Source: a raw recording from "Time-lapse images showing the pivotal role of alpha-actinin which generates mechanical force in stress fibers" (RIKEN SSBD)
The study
The authors use mouse C2C12 myoblasts expressing either an shRNA against all four isoforms of the actin crosslinker alpha-actinin (a knockdown) or a non-targeting shRNA. They film stress fibers by confocal microscopy, do FRAP of GFP-actin, and record cell migration on glass or soft gel.

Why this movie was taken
It is one of several control recordings in a single-cell migration assay, made for comparison with knockdown cells and with other substrates. Live cells expressing the non-targeting shRNA were seeded sparsely on fibronectin-coated 2.3 kPa polyacrylamide gel and grown overnight. Single panel; grey is phase contrast, no fluorescence. 25 frames, 10 min apart, 0 to 240 min; 0.441 µm per pixel, field 353 x 265 µm. No stimulus or drug is recorded. One of 7 focal planes (2 µm apart) is shown per frame; the plane changes at frame 3 (20 min), so a focus or halo step there is from processing. Contrast is fixed, bright halos can clip, and drift is uncorrected. Whole-field brightness changes are probably instrumental; stationary blurred rings or shading are probably out-of-focus material or optics (both inferred).

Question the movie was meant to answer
How do control myoblasts move and change shape on a soft gel over 4 hours?

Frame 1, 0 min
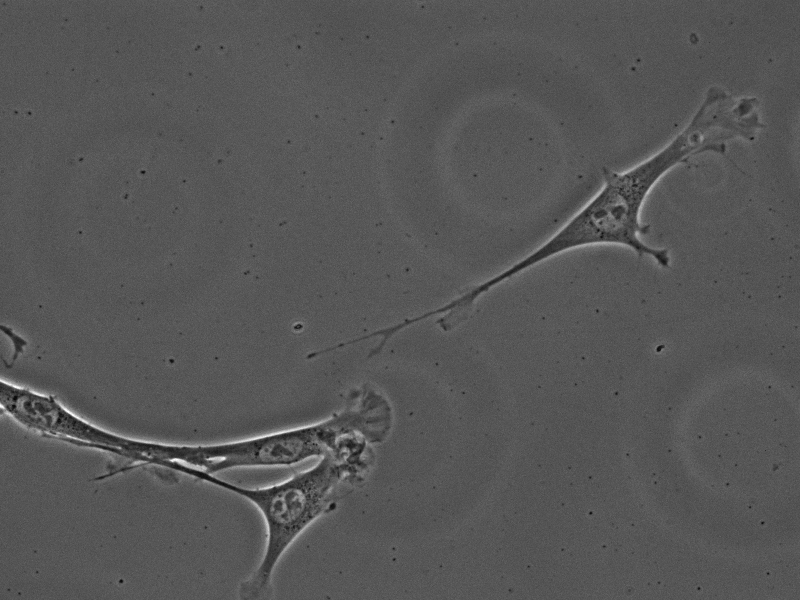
These C2C12 myoblasts, mouse muscle precursors with alpha-actinin intact, crawl by coupling an actin network to fibronectin through integrin adhesions. In such cells, branched actin assembly pushes out a thin lamellipodium, new adhesions anchor it, and myosin II pulling on crosslinked actin bundles draws the body forward and peels off the rear. A 2.3 kPa gel yields under that pull, so adhesions and stress fibers usually mature less than on glass. The recording asks how normal cells move and reshape under these conditions, as the baseline for alpha-actinin loss.

At the start the cells are well attached, spindle-shaped and already polarized. The solitary cell spreads a thin, ragged lamella at one end and trails a long, branched process at the other, probably a tail still held at several adhesion points; a short side protrusion suggests competing fronts. The other cells are in contact: two lie side by side with a third joined along their drawn-out processes. One extends a fan-like lamellipodium with radial ribs, probably actin bundles, beside a phase-bright, folded region that is probably ruffling membrane, though rounded debris is possible. Nuclei with distinct nucleoli indicate interphase. One frame cannot establish direction; the solitary cell will probably move toward its broad end.

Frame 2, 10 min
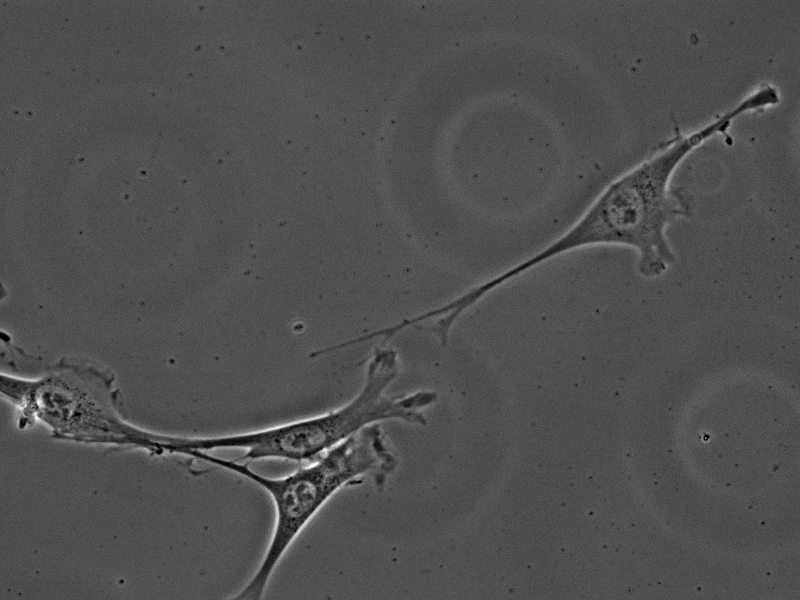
The myoblasts are rebuilding their fronts faster than they release their rears, so their bodies advance while the tails stay attached. The solitary cell's nucleus moves about 7 µm toward its former lamella, as predicted. That lamella has collapsed into a narrow, club-tipped process, while new ruffled protrusions spread from the flank near the nucleus. Actin assembly has probably shifted to these sites as weakly anchored membrane at the old front withdrew. The tail tip barely moves, so its adhesions still hold against the pull.

In the joined group, the fan-shaped lamellipodium has split into two arms, one reaching roughly 20 µm farther out, and that cell's nucleus follows by about 10 µm. Its neighbour now has a flatter, ruffle-edged lamella where the phase-bright folds were, which favours ruffling over debris. The third cell spreads a broad lamella from one flank, yet the shared processes stay connected.

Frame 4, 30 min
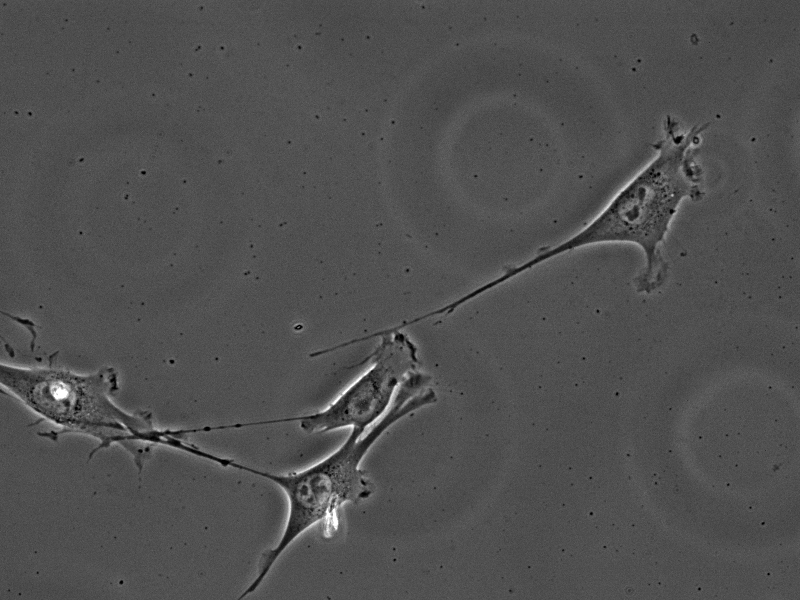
The upper cell of the joined pair now pulls in its rear, the release step that lagged before. Its nucleus advances about 30 µm in 20 min, while its thick tail collapses late in the interval into a beaded thread behind a short, blunt body. Myosin II contraction probably outpulled the weaker rear adhesions, leaving a membrane tether that still reaches the third cell. Its two arms first merge into one lamella, then the front swings toward the solitary cell's tail. The neighbour probably owns the arm now extending alongside it, and its new phase-bright flank folds are probably ruffles.

The solitary cell's club-tipped process holds for 10 min, then withdraws roughly 25 µm. A broad flank lamella spreads and collapses too, leaving ruffles at the apex and a narrow foot. The nucleus advances only about 6 µm: its tail's side branch has largely withdrawn, but the tip remains anchored. Competing, short-lived fronts and that firm rear attachment probably limit its progress.

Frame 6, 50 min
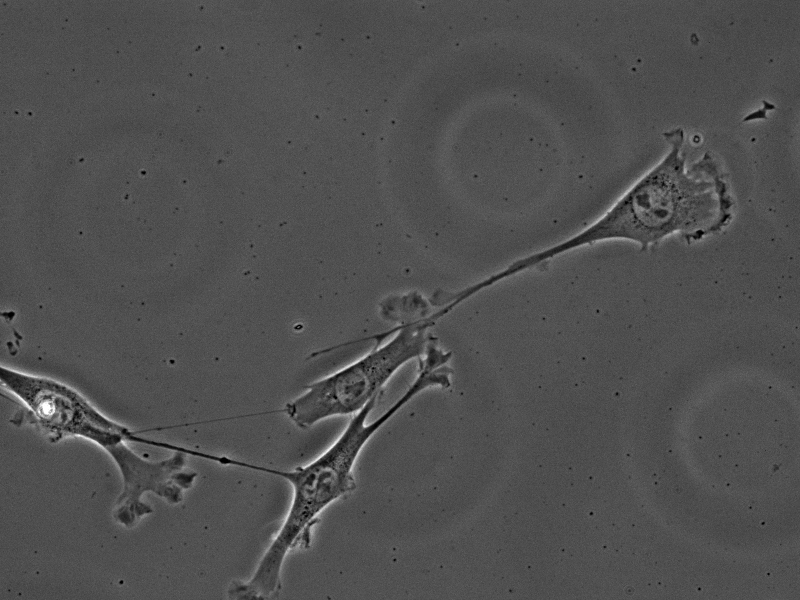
The myoblasts keep redirecting actin assembly, opening fronts even at former rears, so strong protrusion yields little travel. The upper cell's nucleus stops advancing and drifts back about 8 µm as its blunt rear spreads a ruffled edge by 40 min. Its tether thins but holds. Its front, already touching the solitary cell's tail at 30 min, keeps that contact, and by 50 min a lamella has fanned out on the tail's far side; which cell owns it is unclear.

The solitary cell tries two fronts at 40 min, a frayed apical lamella and a foot lengthened by about 15 µm. By 50 min the foot is gone and one ruffled fan occupies the flank ahead of the nucleus, which gains about 9 µm. The tail tip stays anchored, so this polarization is probably not yet freeing the rear.

The third cell extends a forked, ruffle-tipped arm, while its opposite flank withdraws. The lower neighbour's pointed tail becomes a small fan, and the long arm is now clearly continuous with its body, confirming ownership.

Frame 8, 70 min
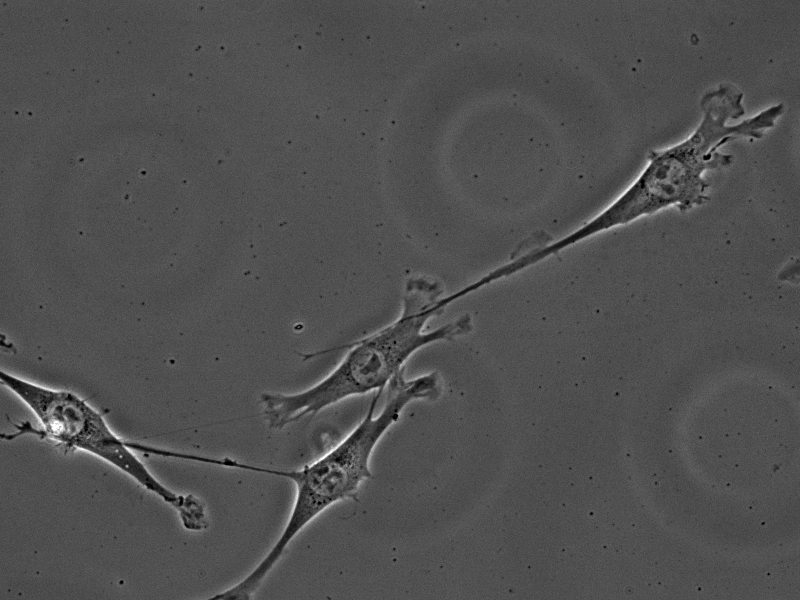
The myoblasts are regaining forward travel, while myosin II tension probably stretches bodies whose ends still hold. The solitary cell drops its flank fan by 60 min and moves actin assembly to the apex, building a rounded lamella and a frayed arm. Its nucleus gains about 13 µm, yet the tail tip stays put. A small lamella on the tail appears progressively closer to the body, about 50 µm in 20 min, probably a travelling actin wave, though successive local protrusions could look the same.

The upper cell's nucleus resumes moving, about 12 µm, behind two front arms, while its rear spreads backward as a fork. One arm lies where the unassigned fan was and joins its body, so it probably owned that fan. The tether is barely visible. The third cell consolidates its forked arm into one narrow process with a ruffled tip. The lower neighbour's arm shortens and broadens as its tail narrows; its nucleus barely moves.

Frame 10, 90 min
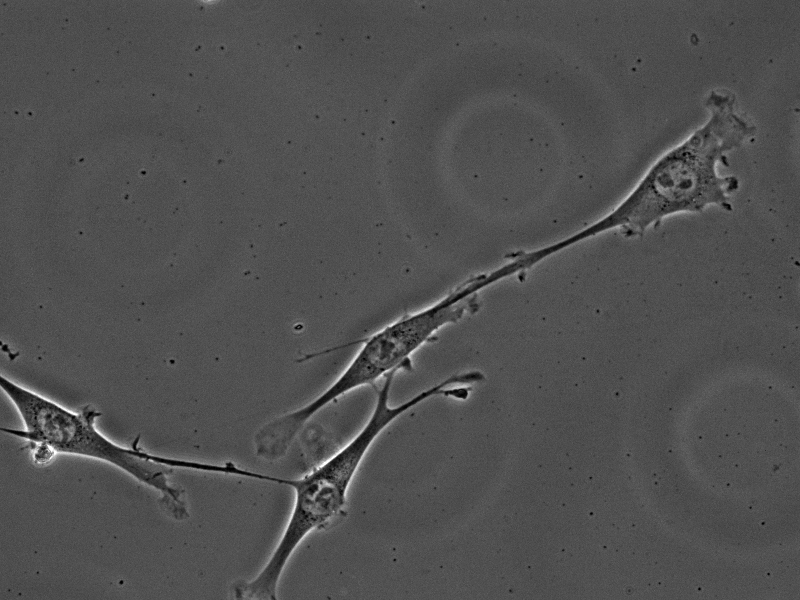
The myoblasts pull in their fronts faster than they anchor them, and mostly lose ground. The solitary cell's lamella and frayed arm collapse into one thin spike by 80 min, and a broad apical lamella re-forms by 90 min. Its nucleus gains only about 5 µm, while the tail tip still holds. The tail's small lamella no longer moves bodyward and shrinks to short ruffles, which weakens the travelling-wave reading and favours local protrusions.

The upper cell withdraws its arms and narrows into a spindle along the solitary cell's tail, which probably guides it by contact. Its nucleus advances about 12 µm, mostly by 80 min, but a pale fan spreads at its rear by 90 min. Its tether is no longer clearly traceable.

The lower neighbour's arm lengthens by about 20 µm and thins, yet its nucleus shifts about 10 µm toward the tail; rearward tension probably dominates. The third cell's ruffled tip collapses, then re-spreads closer in, as its nucleus shifts about 8 µm away from it.

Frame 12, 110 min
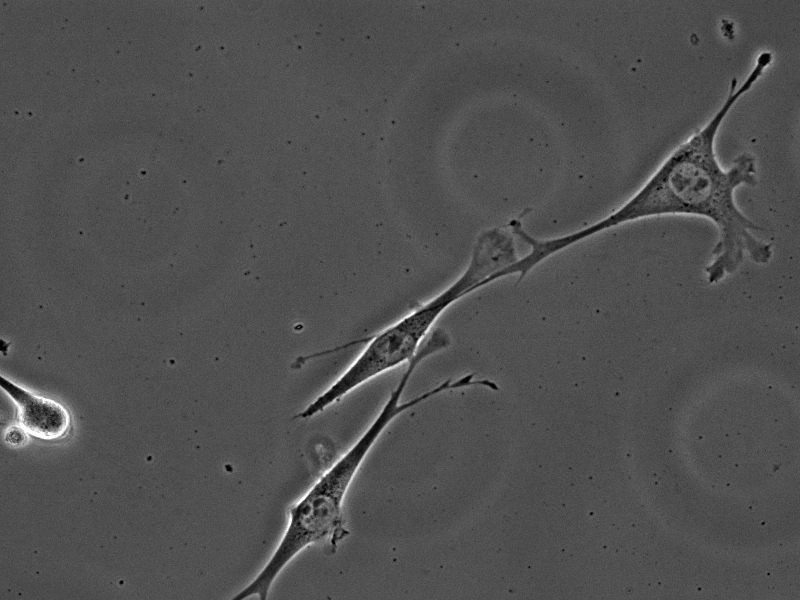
The third cell lets go of the gel and contracts, probably as it enters mitosis. Its nucleoli, distinct at 90 min, fade by 100 min while the cell is still spread, as they do when nucleoli disassemble in prophase. By 100 min its link to the lower neighbour has also parted: the connecting process has a free end beside the third cell but remains rooted in the neighbour, which therefore owns it. By 110 min that process has gone, probably reeled in. The third cell's arm, still ruffled and extended at 100 min, withdraws about 70 µm within 10 min, leaving a rounded, phase-bright teardrop. In other cells, focal adhesions disassemble at mitotic entry and let the margins retract (PMC9106588); myosin II probably recoils the body here, though detachment or damage could look similar.

The upper cell's rear fan reaches about 12 µm farther back as a fork by 100 min, then withdraws about 35 µm to a point, while a fan lamella opens ahead along the solitary cell's tail. This restores polarity, but its nucleus barely moves.

The solitary cell swaps fronts again: its apical lamella collapses into a spike by 100 min, and lobed flank lamellae spread by 110 min. Its nucleus gains about 5 µm. The lower neighbour's nucleus drifts about 6 µm tailward despite a new small fan beneath the upper cell.

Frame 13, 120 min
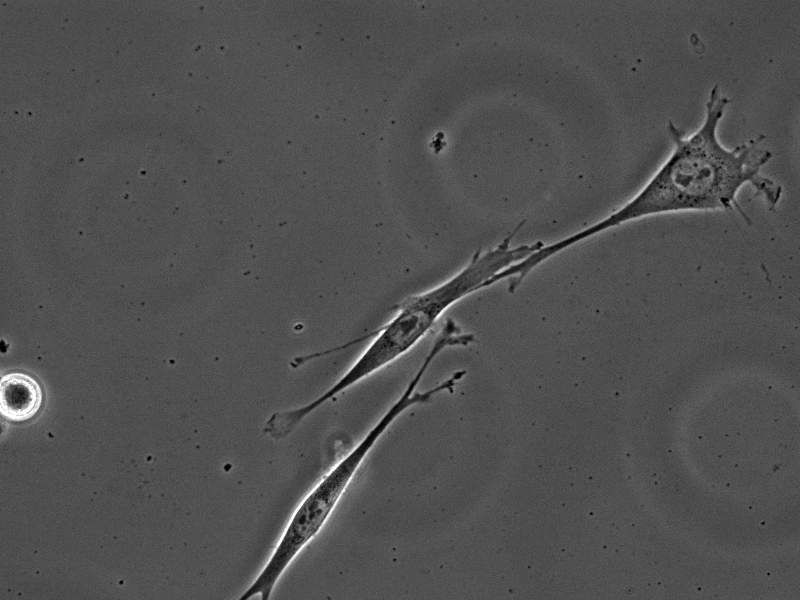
The third cell finishes rounding: its last visible process is gone, and the teardrop has become a phase-bright sphere about 20 µm across. Myosin II tension in its cortex probably keeps it round once most adhesions have let go. The loss of nucleoli before it rounded favours mitosis, but the halo hides any chromosomes, so detachment is not excluded.

The upper cell now converts its polarity into travel. Its smooth fan becomes a spiky lamella reaching about 20 µm farther along the solitary cell's tail, and its nucleus follows by about 11 µm. Yet its pointed rear re-spreads a fan about 12 µm backward, so it is stretched between two active ends.

The solitary cell loses both fronts: its apical spike shortens by about 25 µm and the flank lobes collapse into ruffles and thin retraction fibres. Its nucleus barely shifts and its tail still holds. The lower neighbour narrows into a spindle, trading one arm for another: the long one withdraws about 15 µm while the small fan lengthens into a fork.

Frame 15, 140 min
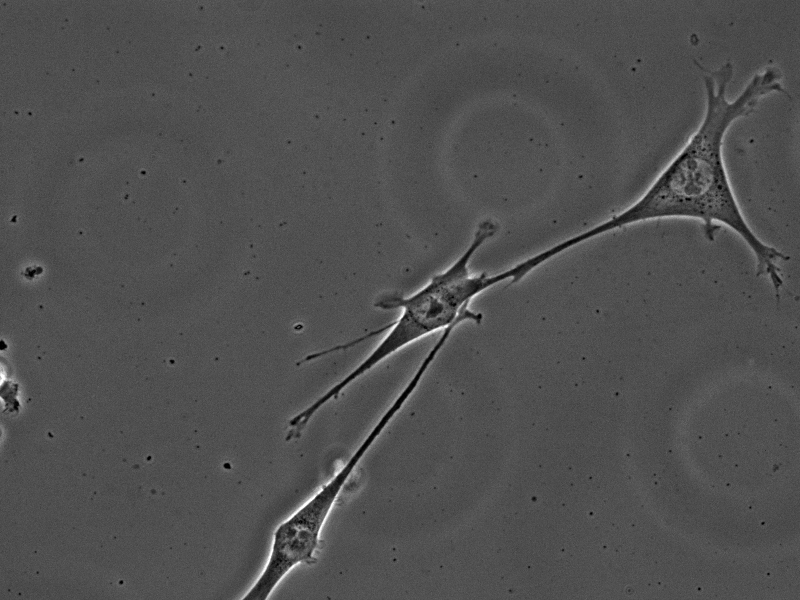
The third cell is most likely dividing. By 130 min the sphere has become two overlapping phase-bright lobes, and by 140 min a ragged lamella spreads from what is probably a daughter. Cytokinesis followed by restored adhesion fits the sequence and its 20-30 min pace, though the field edge cuts the cells off and blebbing could mimic the lobes.

The upper cell's nucleus advances about 12 µm, mostly by 130 min, but its front turns off the solitary cell's tail, ruffles broadly, then narrows to a club-tipped arm. Its rear probes backward about 20 µm to a gel-surface particle and withdraws about 25 µm within 10 min, probably for lack of firm anchorage.

The solitary cell regrows fronts as apical and flank arms, pulling it into a triangle with concave edges, a sign of tension between opposed adhesions. Its nucleus stays put.

The lower neighbour keeps one taut arm reaching beneath the upper cell and loses the other, while its nucleus moves about 13 µm tailward.

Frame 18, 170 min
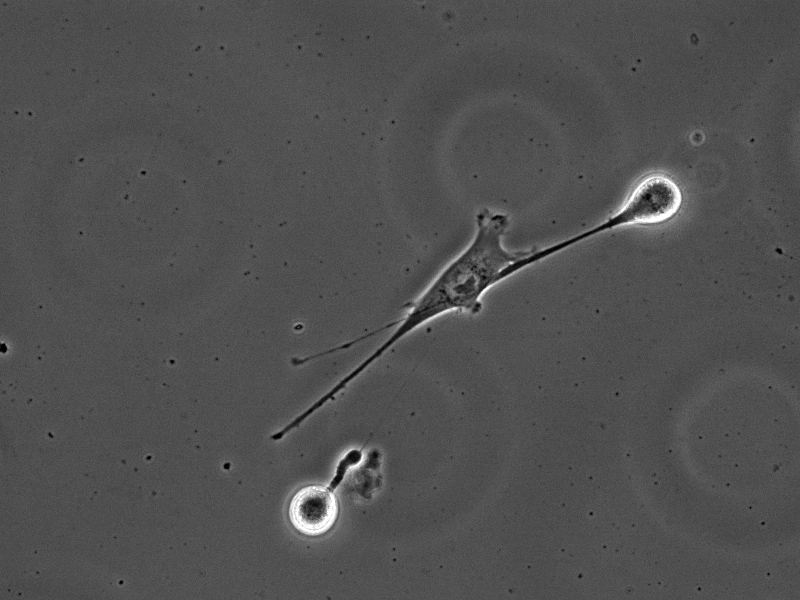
Two more myoblasts round up, probably entering mitosis: in dividing cells, focal adhesions disassemble (PMC9106588) and RhoA-driven cortical myosin II tension pulls the body into a sphere. The lower neighbour slims by 150 min as its nucleoli fade, then rounds by 160 min. Its arm recoils about 35 µm from the upper cell, crumpling, and another 45-50 µm by 170 min, leaving a stub and a fine retraction fibre. A folded clump beside the arm does not withdraw with it, so it is probably debris rather than ruffles.

The solitary cell adds a foot at 150 min and loses it by 160 min, when its nucleoli fade too, then withdraws every front within 10 min into a bright teardrop. Its long-held tail persists. Nucleoli fading just before each rounding, as in the third cell, favours mitosis over stress or detachment, though neither cell yet shows chromosomes or a cleavage furrow.

The upper cell keeps its nucleoli and stays spread: its ruffled front broadens and its nucleus advances about 16 µm by 160 min, mostly after 150 min, then slows as the front shortens. Its rear tip settles about 7 µm farther back by 160 min and holds while the tail thins. The third cell's presumed daughters leave view, so their spreading cannot be confirmed.

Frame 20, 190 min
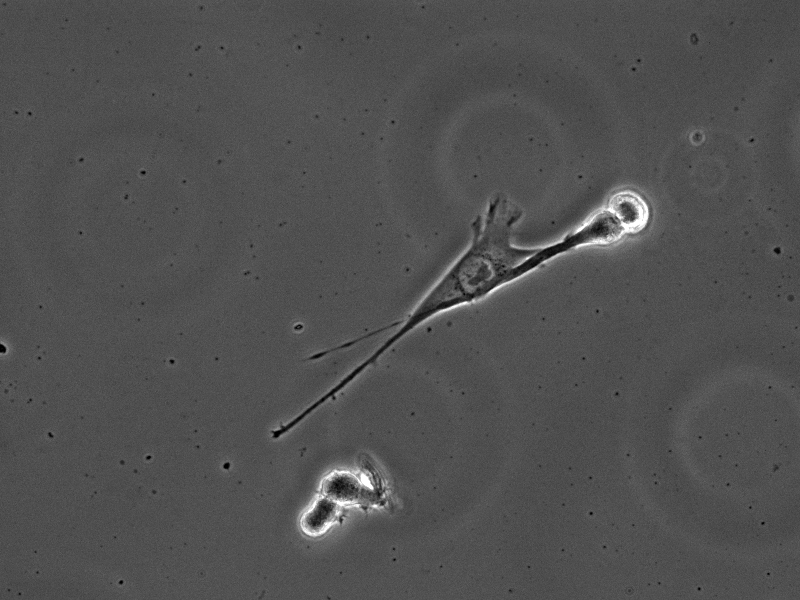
Both rounded myoblasts now divide, which largely settles the doubt I left between mitosis and detachment. The lower neighbour goes from a sphere to two lobes joined by a narrow neck by 180 min, and the solitary cell gains a deep cleft by 190 min. Each does so about 20 min after rounding, as the third cell did. An actomyosin ring probably pinches them, though chromosomes are not resolved.

Both cells cleave roughly across their old processes. In other cells, retained adhesive fibres orient the spindle and guide respreading (PMC7614879), which may apply here: the solitary cell's inner daughter tapers into the still-anchored tail, which thickens, while the outer one stays round. The neighbour's lobes, unequal at 180 min, even out as one spreads a ribbed fan over the clump's site, probably new lamella mixed with debris.

The upper cell stays in interphase. Its front arm reaches about 20 µm ahead, then shortens into a broad, ridged lamella. Its nucleus gains about 8 µm while its rear tip holds, so the tail between them stretches.

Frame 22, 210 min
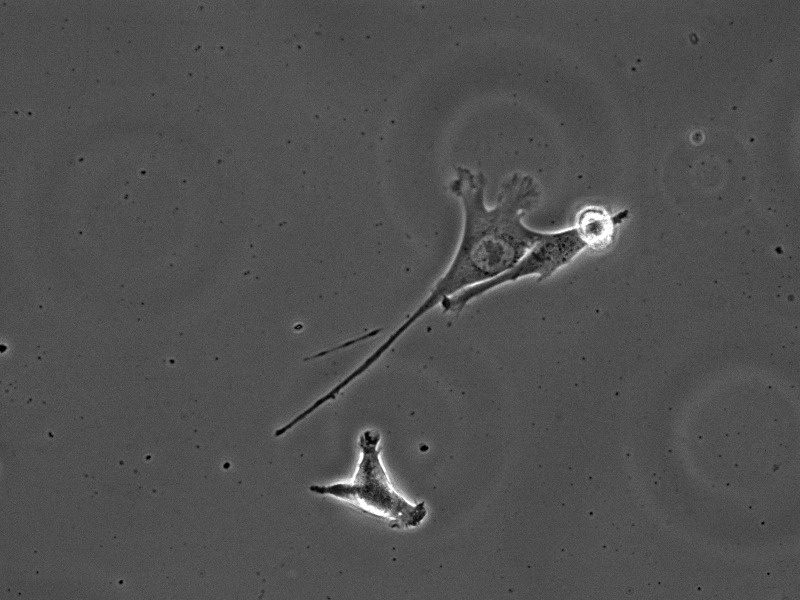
The two new daughter pairs are leaving mitosis at different rates, and the solitary cell's old tail appears to have snapped. Its inner daughter flattens beside the upper cell and ruffles along its flank. The outer one stays round, shifting about 15 µm inward. A ruffled foot spreads from beneath it by 200 min and narrows to a stub; it could belong to the round daughter or to its flat sister, whose edge runs under the sphere. Adhesion on the tail side probably returned first.

By 200 min a roughly 40 µm strand lies isolated on the gel, in line with the inner daughter's process, which by 210 min ends about 28 µm short of it. The strand is probably the distal tail: its adhesions held while the thin process broke under tension, though an unresolved tether may remain.

The lower neighbour's lobes respread into a ruffled sheet, then a three-armed body. No clear boundary shows, so the daughters may overlap, or cleavage may have regressed.

The upper cell's nucleus advances about 11 µm, mostly by 200 min, before its front splits into two diverging arms; its rear tip barely slips.

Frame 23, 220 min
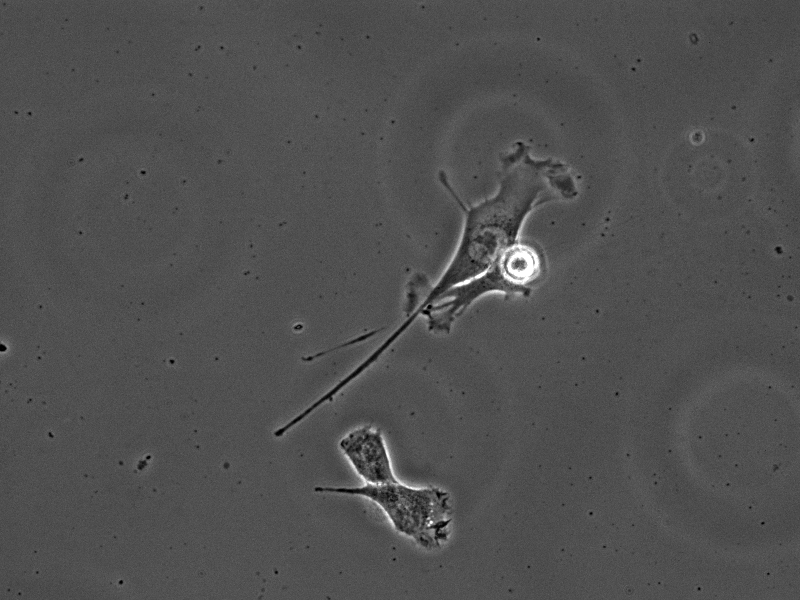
The lower neighbour's daughters now separate visibly, which makes the regressed cleavage I raised unlikely. Two spread, granular lobes meet at a narrow waist crossed by a phase-bright line, probably their new boundary. The lower one ruffles broadly and keeps the thin arm, while the upper one widens into a blunt lamella. Both have probably rebuilt adhesions and branched actin within about 40 min of cleavage.

The solitary cell's outer daughter stays spherical but shifts about 36 µm inward, against the upper cell, and its stub disappears. So far and fast without spreading, it was probably pulled rather than crawling: the inner daughter shortens from that end, perhaps dragging its sister through a residual midbody bridge. The inner daughter spreads a ribbed fan at its tailward end. A pale lamella across the upper cell's tail may belong to either cell.

The upper cell settles its front competition: one arm withdraws to a club-tipped thread while the other reaches about 20 µm ahead. Its nucleus advances only about 4 µm, and its rear tip holds.

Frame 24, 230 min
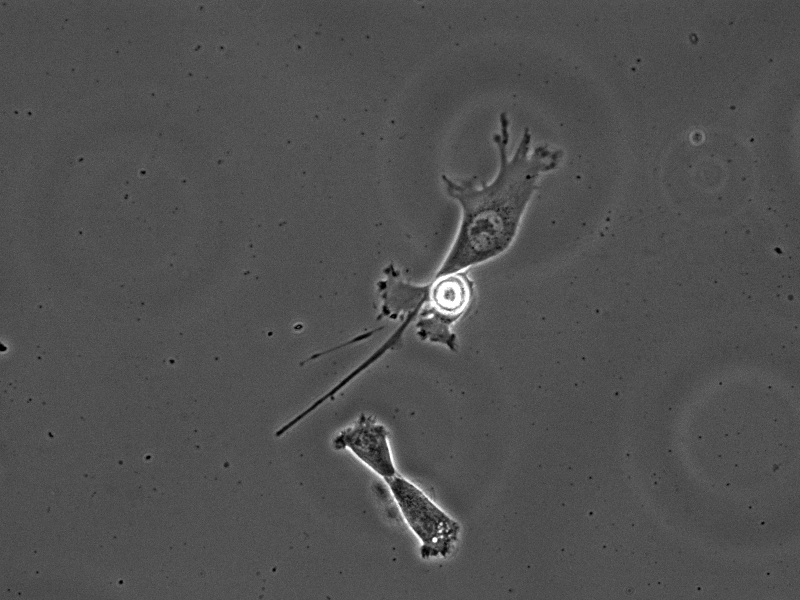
The lower neighbour's daughters are pulling apart, each now polarized away from its sister. Their waist thins to a neck only a few µm wide, probably a midbody bridge, and ruffles concentrate at the two opposite ends. The lower daughter reels in its roughly 21 µm arm. A blurred patch, faint beside that cell 10 min earlier, is clearer beside the neck and may be lifted membrane or debris. Opposed crawling probably stretches the bridge, but it has not visibly parted.

The solitary cell's outer daughter stays spherical and travels another 33 µm or so tailward, again too fast for an unspread cell to crawl. Its sister's flattened body along the upper cell is no longer distinct and has probably contracted beneath the sphere, which supports towing, by a bridge or simple adhesion. Ruffle-edged fans spread on both sides of the upper cell's tail; the sister probably owns the one beneath the sphere.

The upper cell reopens its front competition, which I called settled too early: it sends out several arms, one thin and beaded. Its nucleus gains about 7 µm while the rear tip holds.

